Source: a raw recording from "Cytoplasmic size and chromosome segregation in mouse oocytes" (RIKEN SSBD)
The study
The authors halve or double the cytoplasm of mouse oocytes, film controls alongside, and examine the spindle, which forms without centrosomes, and the chromosomes during meiosis I.

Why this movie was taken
It is one of many recordings made to compare oocytes of different cytoplasmic size; it was not chosen for what it shows and may be uneventful. Whether this oocyte is halved, doubled or a control was not recorded. Left panel: confocal fluorescence, a maximum projection of 11 planes 4 µm apart; green (EGFP channel) is probably spindle microtubules and magenta (mCherry channel) probably chromosomes, both inferred because the archive names no markers. Right panel: transmitted light, middle plane only. Scale 0.119 µm per pixel, a field of 53 µm, which may not hold a whole oocyte. There are 200 frames about 5.02 min apart, 0 to 1000 min; the stage at the start is not recorded. Whole-field jumps are probably the microscope re-centring on chromosomes, so other cells may come into view. Images are smoothed, with fixed contrast per channel; bleaching is uncorrected. Black frames (23) are missing data.

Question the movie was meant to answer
How do the spindle and chromosomes behave over time during meiosis I, and does this differ with cytoplasmic size?

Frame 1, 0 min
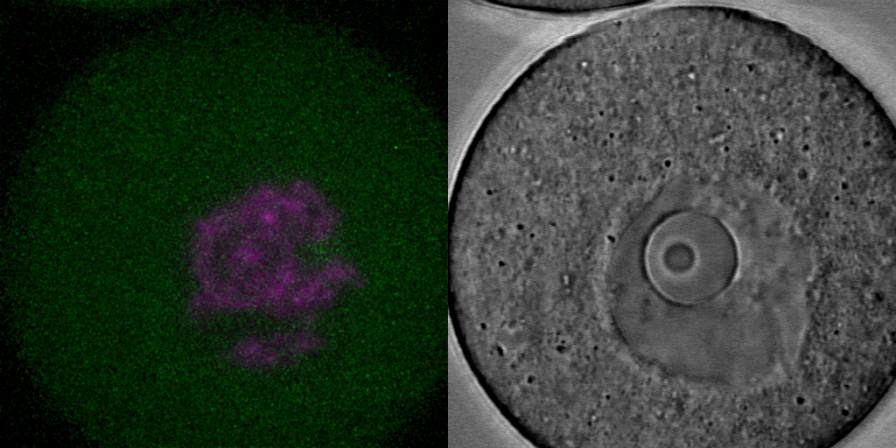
This is a mouse oocyte still in or just leaving prophase I arrest, with its nucleus, the germinal vesicle (GV), not yet dispersed. The granule-poor nucleoplasm is about 24 µm across and holds a large round nucleolus containing a vacuole-like inclusion. The nuclear border is scalloped, so envelope breakdown may be near, but one frame cannot show that. The probable chromosome signal forms a diffuse, uneven mass within the nucleus rather than separate compact bivalents. The probable microtubule reporter is dim and spread through the cytoplasm, with no spindle or prominent asters, as expected if it is mostly unpolymerised or only sparsely bound.

In mouse oocytes generally, CDK1 activation triggers GV breakdown. Many acentriolar organising centres and chromatin-driven assembly then build a microtubule ball that becomes bipolar. Bivalents align, the spindle moves to the cortex, and anaphase extrudes a small polar body.

The experiment asks how cytoplasmic volume, which sets the supply of spindle components and dilutes nuclear factors released at breakdown, alters this sequence. The visible outline suggests a diameter near 56 µm, against the usual 70–80 µm, so this may be a halved oocyte, although an off-equator section would also look small.

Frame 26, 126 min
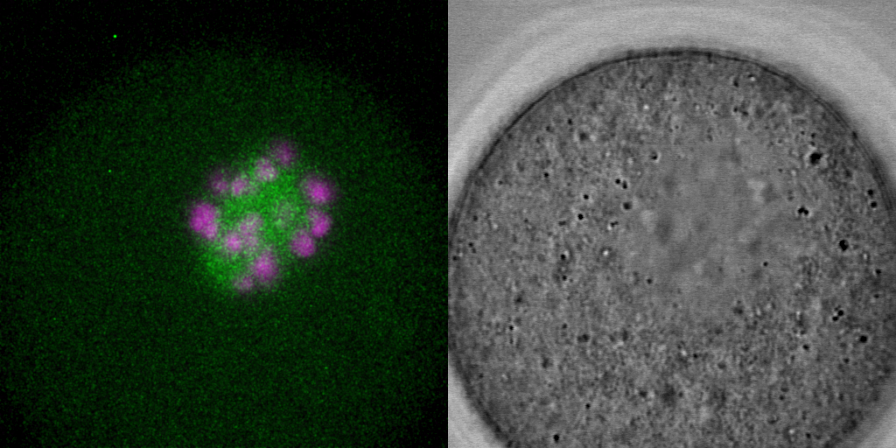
The oocyte has resumed meiosis and reached early prometaphase, with chromosomes spread over the surface of a microtubule ball. Nucleus and nucleolus were still present at 25 min but gone by 30 min, so GV breakdown fell within those five minutes, presumably triggered by CDK1. The chromatin, which had partly ringed the nucleolus, condensed over the same step into a bright, irregular clump. By 55–60 min the probable microtubule reporter had gathered around this clump, consistent with local assembly driven by chromatin and acentriolar organising centres.

By 85 min the clump was loosening, with a few chromosomes already apart. Now roughly a dozen bodies, fewer than the expected 20 bivalents because some overlap in projection, lie mostly around a microtubule mass, the whole about 17 µm across. In mouse oocytes generally, growing microtubules and chromokinesin-type forces probably push chromosome arms outward like this before a belt forms. No clear poles or aligned plate are visible, and a granule-poor zone persists around the assembly.

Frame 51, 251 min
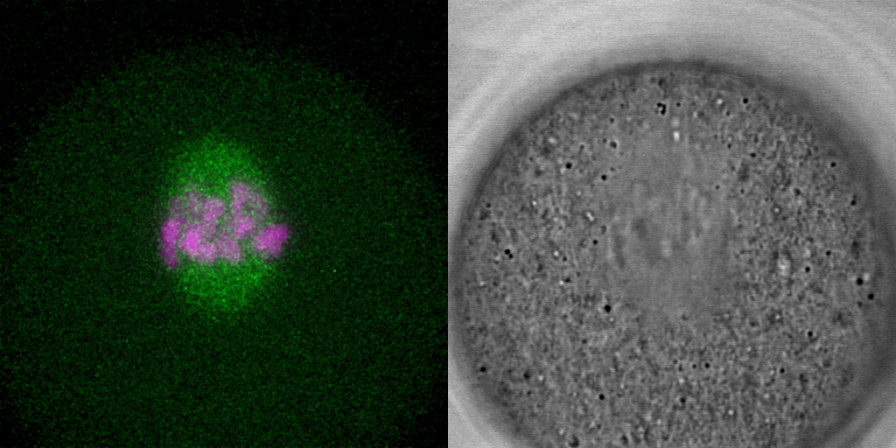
The oocyte has turned its microtubule ball into a bipolar spindle and is congressing its bivalents, about 3.7 h after GV breakdown. By 146 min microtubules extended beyond the chromosomes on one side, and by 166 min on two opposite sides, so bipolarity emerged gradually. In mouse oocytes generally, kinesin-5 drives this by sliding antiparallel microtubules and sorting acentriolar organising centres toward opposite ends.

Congression lagged behind. Chromosomes were still scattered at 191 min, and at 231 min one lay near a pole; by 251 min none is separate there, so it has probably joined the others. The band is still about 11 µm deep on a spindle roughly 21 µm long with broad poles: late prometaphase, not a tight plate. Chromosomes now appear as streaks along the spindle axis in transmitted light, suggesting that bivalents are being stretched by opposing poles.

The spindle axis turned until it pointed at the nearest cortex, though whole-oocyte rotation could contribute. The chromosomes still lie only about 6 µm from the oocyte's centre, and the leading pole is about 9 µm short of the cortex, so migration has hardly begun.

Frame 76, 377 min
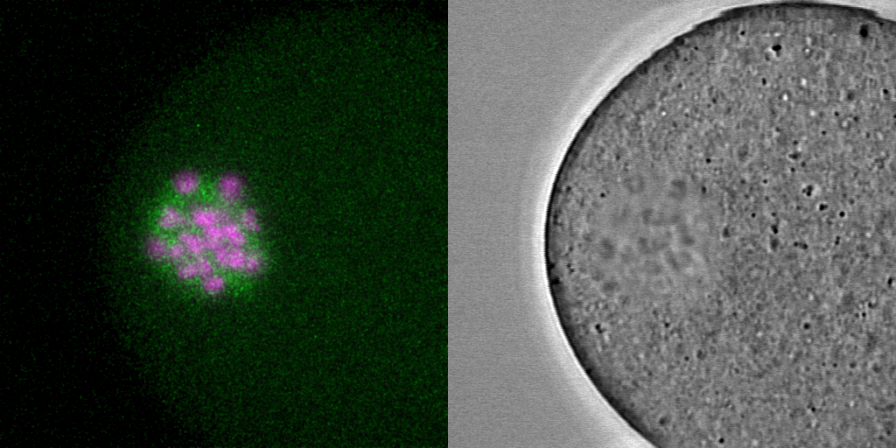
The oocyte still holds its bivalents on one spindle, now probably seen nearly end-on, and has moved that spindle well off centre without starting anaphase. Congression was unsteady: at 271 min a narrower belt crossed a spindle about 23 µm long, with chromosomes outside at both edges, then it loosened. The axis tilted by 312 min, and the long poles disappeared from view. Chromosomes now form a disc about 14 µm across with some 17 countable bodies, and their streaks have shortened to spots, fitting stretched bivalents viewed along their axis. Return to a microtubule ball is less likely, because parallel streaks were visible at 357 min. This view cannot show how tightly they align.

The spindle's middle lay within about 6 µm of the oocyte's centre until 312 min, 12–14 µm away by 332–357 min and about 16 µm now, its edge within 3–6 µm of the cortex. Rolling of the oocyte about its centre could bring a hidden offset into view but cannot create one, and the chromosomes stayed close to the oocyte's widest plane throughout, so much of this is probably real outward movement. Actin organised by formin-2 drives such migration in other mouse oocytes. The outline, still about 55 µm, strengthens the case for a halved oocyte.

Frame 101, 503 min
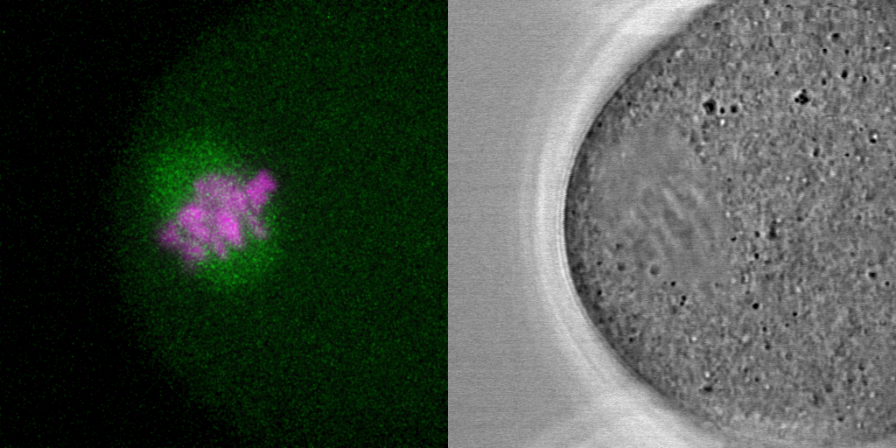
The oocyte is still in metaphase-like meiosis I about 8 h after GV breakdown, its bivalents under tension on a spindle that keeps turning beneath the cortex. By 442 min two poles had come back into view on either side of a chromosome band about 6 µm deep. This supports the end-on reading at 377 min over a return to a microtubule ball. The axis then swung past parallel to the nearby cortex and now lies oblique to it. Chromosome streaks turned with it, fitting bivalents pulled toward opposite poles, although whole-oocyte rotation could account for much of the swing.

The spindle remains about 19 µm long, one end now roughly 3–4 µm from the cortex. The chromosome band looks deeper, about 9 µm, but tilt or loosened alignment could explain that. No two separated sets are visible, so anaphase is not shown. Securin and cyclin B1 are probably still protecting cohesion, and 8 h is not unusually late for mouse oocytes.

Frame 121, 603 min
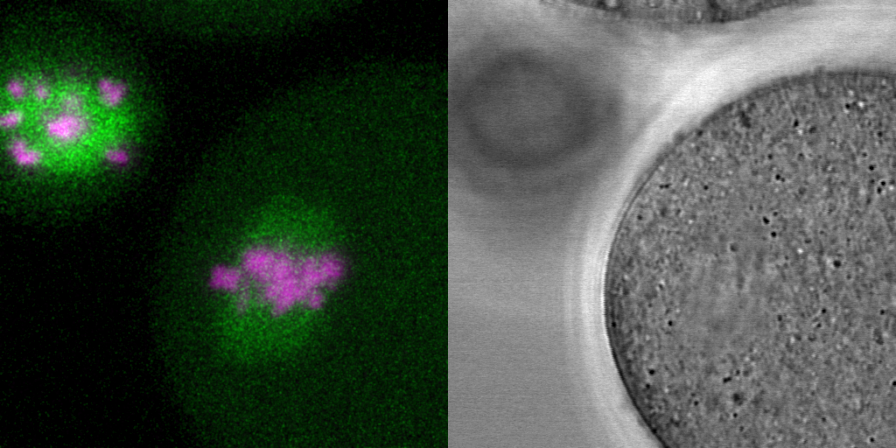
The oocyte remains in metaphase-like meiosis I, about 9.5 h after GV breakdown, holding its bivalents on one spindle without segregating them. At 538 min the chromosomes formed a disc with separate bodies at its rim, and their streaks shortened to spots. By 553 min they were a belt between two poles again, so the spindle probably tilted nearly end-on and back. The 9 µm depth at 503 min was therefore probably partly tilt, although 588 and 603 min again show an uneven belt, now about 8 µm deep.

The roughly 20 µm spindle lies nearly parallel to the nearest cortex, with its closest edge about 6–7 µm away, so it stays off centre without clear cortical engagement. Checkpoint signalling or incomplete APC/C activation could be delaying anaphase; in a companion recording an oocyte of similar size began anaphase about 9 h after breakdown.

A small, roughly 20 µm cell, in view since about 530 min, carries chromosomes around a bright microtubule mass. It is not this oocyte's polar body, since no division was visible. It is probably the first polar body of a neighbouring oocyte: in the companion recording, polar bodies of 21–23 µm spread their chromosomes and rebuild spindles within hours of extrusion. A nucleus-containing fragment left from micromanipulation is less likely. Its sharper appearance may reflect focus rather than new assembly.

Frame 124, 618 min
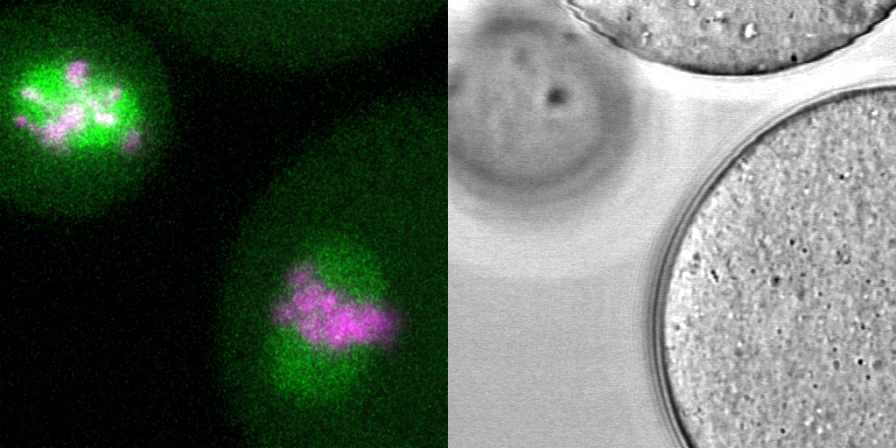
The oocyte remains in metaphase-like meiosis I, about 9.7 h after GV breakdown, with its bivalents in one uneven band between two spindle halves and no anaphase. A chromosome body that stood apart on the cortical side at 603 and 613 min can no longer be distinguished from the band at 618 min. It may have been drawn in, but the band has also tilted, so overlap in projection would look the same. The spindle is still roughly 20 µm long and about 6 µm from the cortex. Its granule-poor zone has left the transmitted-light plane, so bivalent stretching cannot be checked here.

In the small cell, chromosomes that ringed the microtubule mass now lie across it, through rearrangement or rotation. Its stronger microtubule signal could reflect assembly or focus. Its outline, now clearer, suggests about 24 µm rather than 20. Its gap from the followed oocyte widened by several micrometres, so it is not tethered to this oocyte, which fits a polar body shed by a neighbour.

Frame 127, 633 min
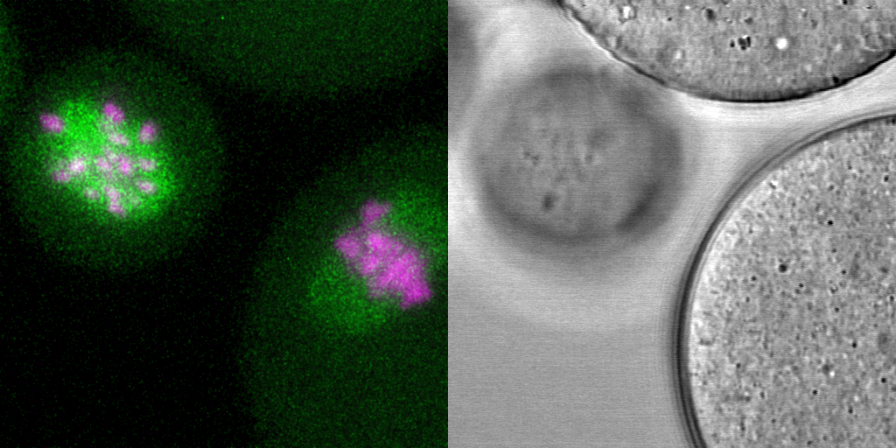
The oocyte stays in metaphase-like meiosis I, about 10 h after GV breakdown, with its bivalents in one uneven band between two spindle halves and no separated sets. The band has turned by roughly 30°, while the spindle has moved around the oocyte's centre in the same direction. The axis remains roughly parallel to the nearest cortex, about 7 µm away, so the whole oocyte probably rolled; a spindle gliding beneath the cortex would look similar. A chromosome body again juts from the band's end, favouring overlap over capture in my 618 min note.

The small cell, probably a neighbour's polar body, is organising an elongated spindle but has not aligned its chromosomes. Its microtubule mass was compact at 623 min, elongated to about 19 µm with chromosomes near its middle and at one end at 628 min, and now looks rounder and dimmer, with about 15 scattered bodies, several at its rim. Such rapid swings between long and round fit one spindle turning toward and away from the viewer better than assembly and collapse within ten minutes.

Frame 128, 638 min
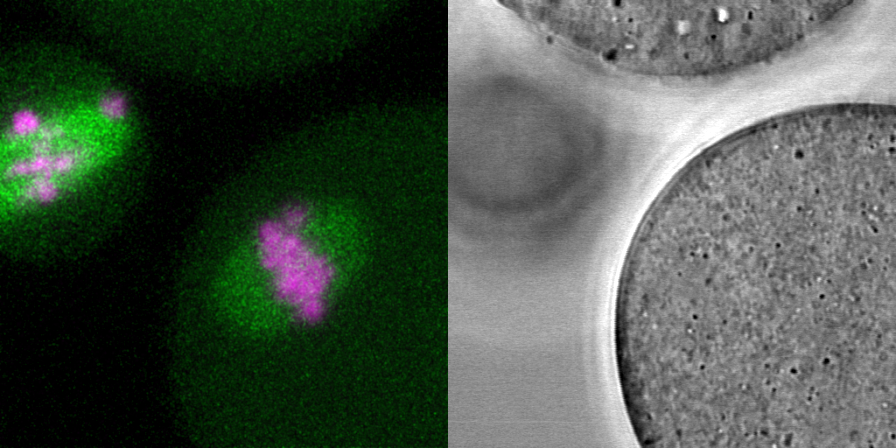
The oocyte stays in metaphase-like meiosis I, about 10 h after GV breakdown, its bivalents still in one undivided band between two clear spindle halves. The band now looks about 5–6 µm deep instead of about 7 µm. The spindle has probably rolled to a more side-on view, which would narrow the band without real congression; slight tightening is possible. The spindle, about 22 µm long, remains oblique to parallel to the nearest cortex, one end about 5 µm from it. That end appears closer than before, but five minutes with the oocyte turning does not establish migration.

In the small cell, the microtubule mass is elongated again, at least 18 µm long, resembling 628 min, so the rounder view at 633 min was probably the same spindle from another angle. Several chromosomes cluster across it, but one sits at its visible end, so congression is incomplete. Its other end lies outside the field, leaving bipolarity unproven.

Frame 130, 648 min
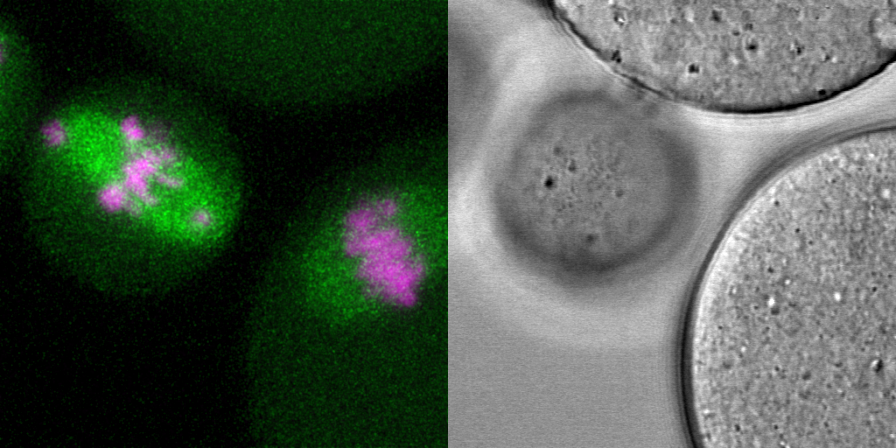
The small cell has built a bipolar spindle but has not aligned all its chromosomes. With the whole cell in view, two microtubule regions flank a central chromosome cluster, and one chromosome lies near each end. This resolves my 638 min doubt in favour of bipolarity, although the ends are broad and poorly focused. Most chromosomes remain central, so the outer two are better read as uncongressed than as anaphase. If this is a neighbour's first polar body, it has entered a meiosis II-like state and these are probably dyads. Polar bodies in a companion recording likewise form bipolar spindles with chromosomes stranded at the poles.

The spindle axis swung by roughly 100° over 10 min, passing through an intermediate angle at 643 min, most likely because the cell rolled. At about 23–24 µm, the spindle nearly spans the roughly 25 µm cell, leaving little room for it to lengthen or move.

The oocyte remains in metaphase-like meiosis I, about 10.2 h after GV breakdown. Its band tilted at 643 min and then tilted back, still undivided, so neither anaphase nor further spindle migration is shown.

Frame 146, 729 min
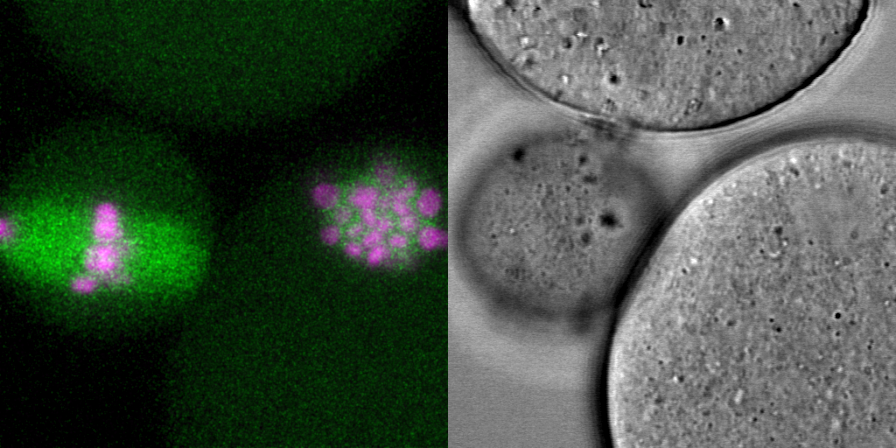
The small cell has tightened most of its chromosomes into a metaphase-like plate, but its congression remains incomplete. At 663 min one chromosome sat inside one spindle half and another body lay at the opposite pole. By 688 min only one pole had outliers, so the first chromosome probably joined the plate. At least one body still lies at a pole, and the plate is about 4 µm deep. Two bodies were visible there at 704 min, either two chromosomes or the two chromatids of one. The axis kept swinging, with an end-on view at 673 min, and granules rearranged too, favouring rolling of the whole cell. Poor attachment could sustain checkpoint signalling, but a polar body in meiosis II might also simply arrest, as eggs do.

Granular remnants lie at this cell's contact with the other large oocyte from about 663 min. Freshly extruded polar bodies in a companion recording have similar remnants, so that oocyte may be its parent.

The oocyte remains in metaphase-like meiosis I, nearly 12 h after GV breakdown, which is now late for many mouse oocytes. Its undivided band, still uneven at 714 min, has become a roughly 15 µm disc of separated bodies, best explained by another end-on tilt. The disc's edge appears 3–4 µm from the cortex, but this view cannot establish further migration or exclude early separation along the axis.

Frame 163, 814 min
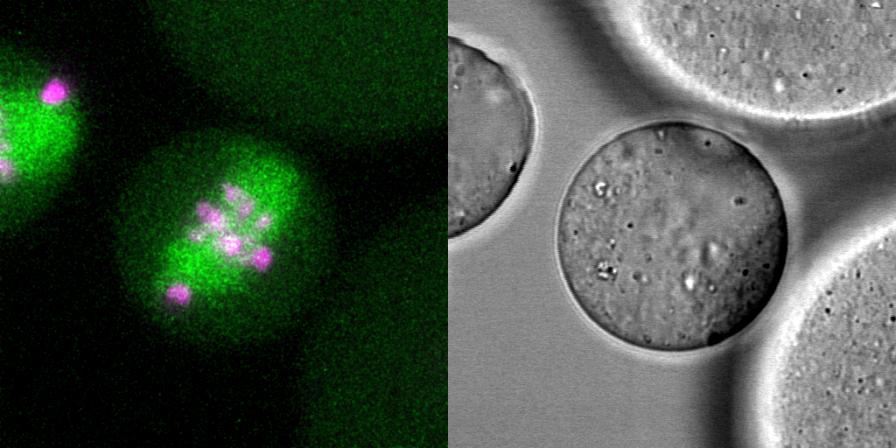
The small cell remains metaphase-like on a bipolar spindle. One chromosome body persists at one pole while the rest occupy its spindle centre. The plate narrowed to about 5 µm deep at 799 min, but its chromosomes now span about 8 µm. Similar spreading at 774 min was followed by narrowing, so this could reflect tilt or unstable alignment rather than anaphase. The polar chromosome probably lacks stable attachment to both poles, which could sustain checkpoint inhibition of APC/C; meiosis II arrest in a polar body would hold the cell here too.

The field has shifted, probably by re-centring on this cell, whose place between the two large cells supports its identity. Another small cell beside it has microtubules and a bright peripheral chromosome, so it is probably a second neighbour's polar body, only partly visible.

The followed oocyte's chromosomes are now out of view. At 784 min they formed one group between two spindle halves, arguing against the early separation left open at 729 min. They still looked undivided at 804 min, about 13 h after GV breakdown, and only their fading edge remained in the imaged planes at 809 min.

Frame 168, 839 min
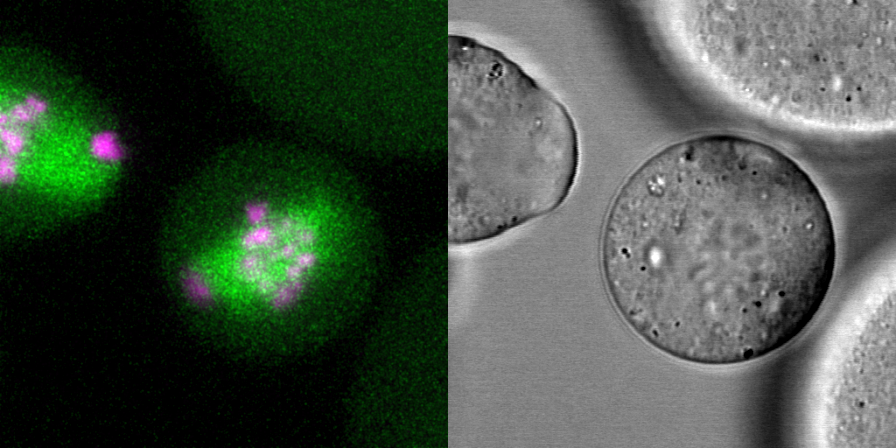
The second small cell has begun to deform at the spindle pole carrying its outlying chromosome. Its outline was round at 814 and 819 min, tapered by 824 min, and now bulges by a few micrometres over that chromosome. More of this cell is in view, and a spindle half lies between the pole and a plate-like chromosome group. In mouse eggs, chromatin near the cortex organises an actin cap and myosin ring that can protrude (PMC3179692), which could drive this bulge, though a spindle too long for the cell may be pushing outward. The cell is itself probably a first polar body, so a bulge could precede an attempted second division, but no separating chromosome sets or completed division are visible.

The central small cell remains metaphase-like, its polar chromosome still uncongressed at the same pole. Its other chromosomes formed two rough rows about 4 µm apart at 834 min but are one broad disc again at 839 min. A tilting belt or ring explains this better than anaphase. The followed oocyte's chromosomes remain out of view.

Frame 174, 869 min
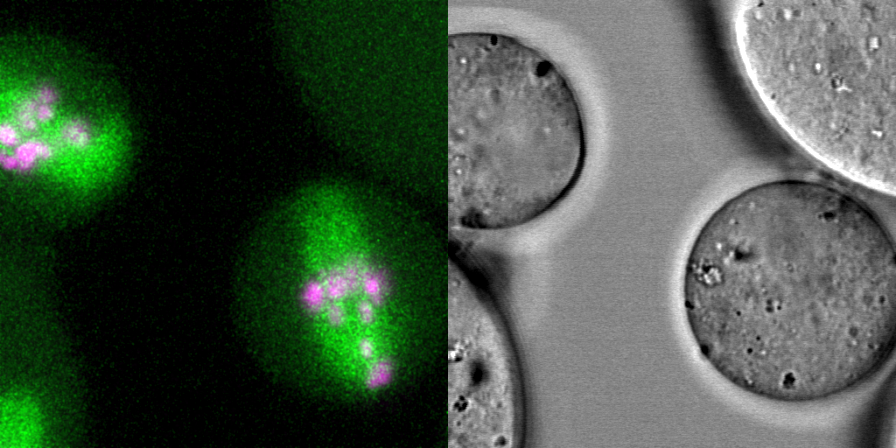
The central small cell still cannot bring every chromosome onto its spindle equator, and anaphase has not begun. Its spindle has turned nearly side-on, probably by rolling, and at about 24 µm almost fills the 26 µm cell. Most chromosomes form an uneven band, with a few trailing toward the same pole that has long held the outlier. Two bodies there have kept a spacing of about 3–4 µm since 859 min. They could be the two chromatids of one chromosome or two separate chromosomes, so the 704 min question stays open, though a gap this wide favours two. Either could keep checkpoint signalling active.

The second small cell's bulge did not become a division. It was still pronounced at 849 min, but the outline relaxed at 854–859 min and is now round. The outlying chromosome, once beneath the bulge, now appears about 6 µm inside the cortex, through inward movement or rolling. The attempted division I raised at 839 min therefore loses support; transient contractility or spindle pushing remains possible, and rolling may hide residual deformation.

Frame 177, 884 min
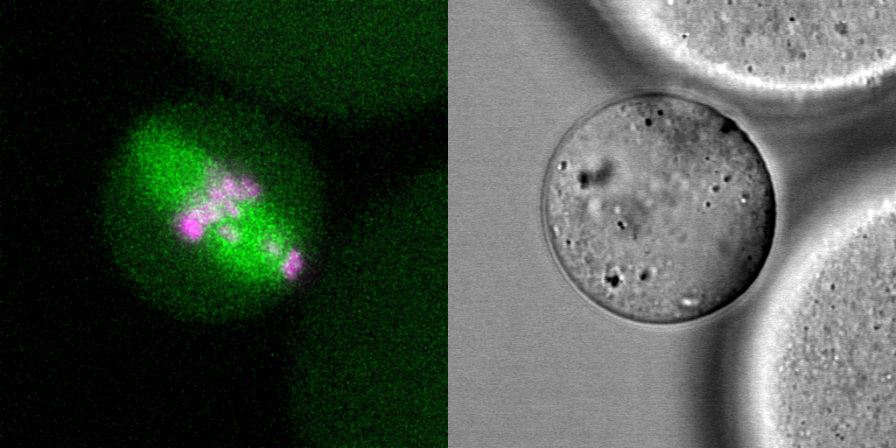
The central small cell stays metaphase-like, nearly 4 h after it first looked bipolar. Its polar outlier is still uncongressed, and no anaphase is visible. The spindle, about 24 µm long in a cell of roughly 26 µm, has turned by about 30°. The granules rearranged too, so the whole cell probably rolled.

Most chromosomes now form a tighter band, about 5 µm deep. Of the two bodies trailing poleward at 869 min, only one stands clearly apart now. The other may have congressed or be hidden by overlap.

The two polar bodies of chromatin turned with the spindle, stayed 3–4 µm apart and kept pointing along its axis. They could be linked, but their spacing and unequal brightness fit two independent chromosomes at least as well. The outermost lies about 2 µm from the cortex, yet the outline there is smooth, so cortical proximity alone has not produced a visible bulge.

The second small cell still looked rounded at 874 min but has left view, so any later deformation cannot be followed.

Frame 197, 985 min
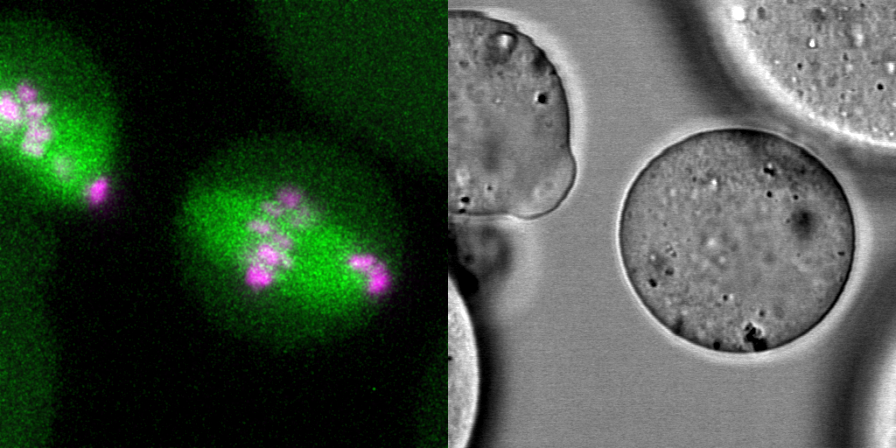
The central small cell has gathered more chromosomes at one pole and still shows no anaphase, nearly 6 h after it first looked bipolar. Its polar group lay across the spindle axis at 920 min and looked like three bodies at 950 min. Chromatin there roughly doubled in projected area between 884 and 940 min, from about 11 to 22 µm², so two or three chromosomes fit better than one, and a body partway to the pole at 920 min may have joined them. Overlap and rolling contribute, since the area has varied since. The other chromosomes spread at 920 min and are now an uneven band, suggesting unstable alignment, tilt or both. Missing biorientation could sustain checkpoint signalling, alongside any meiosis II-type arrest.

What is probably the second small cell has returned, with a bulge about 7 µm wide over its outlying chromosome and nearby spindle pole. Recurrence strengthens local cortical activation by chromatin or spindle pushing over a passing fluctuation. One bright chromosome body lies in the bulge with a fainter one behind it, while the others remain grouped, so this is neither anaphase nor normal polar body extrusion. The central cell's polar chromosomes also lie within about 2 µm of the cortex, yet its outline stays smooth.

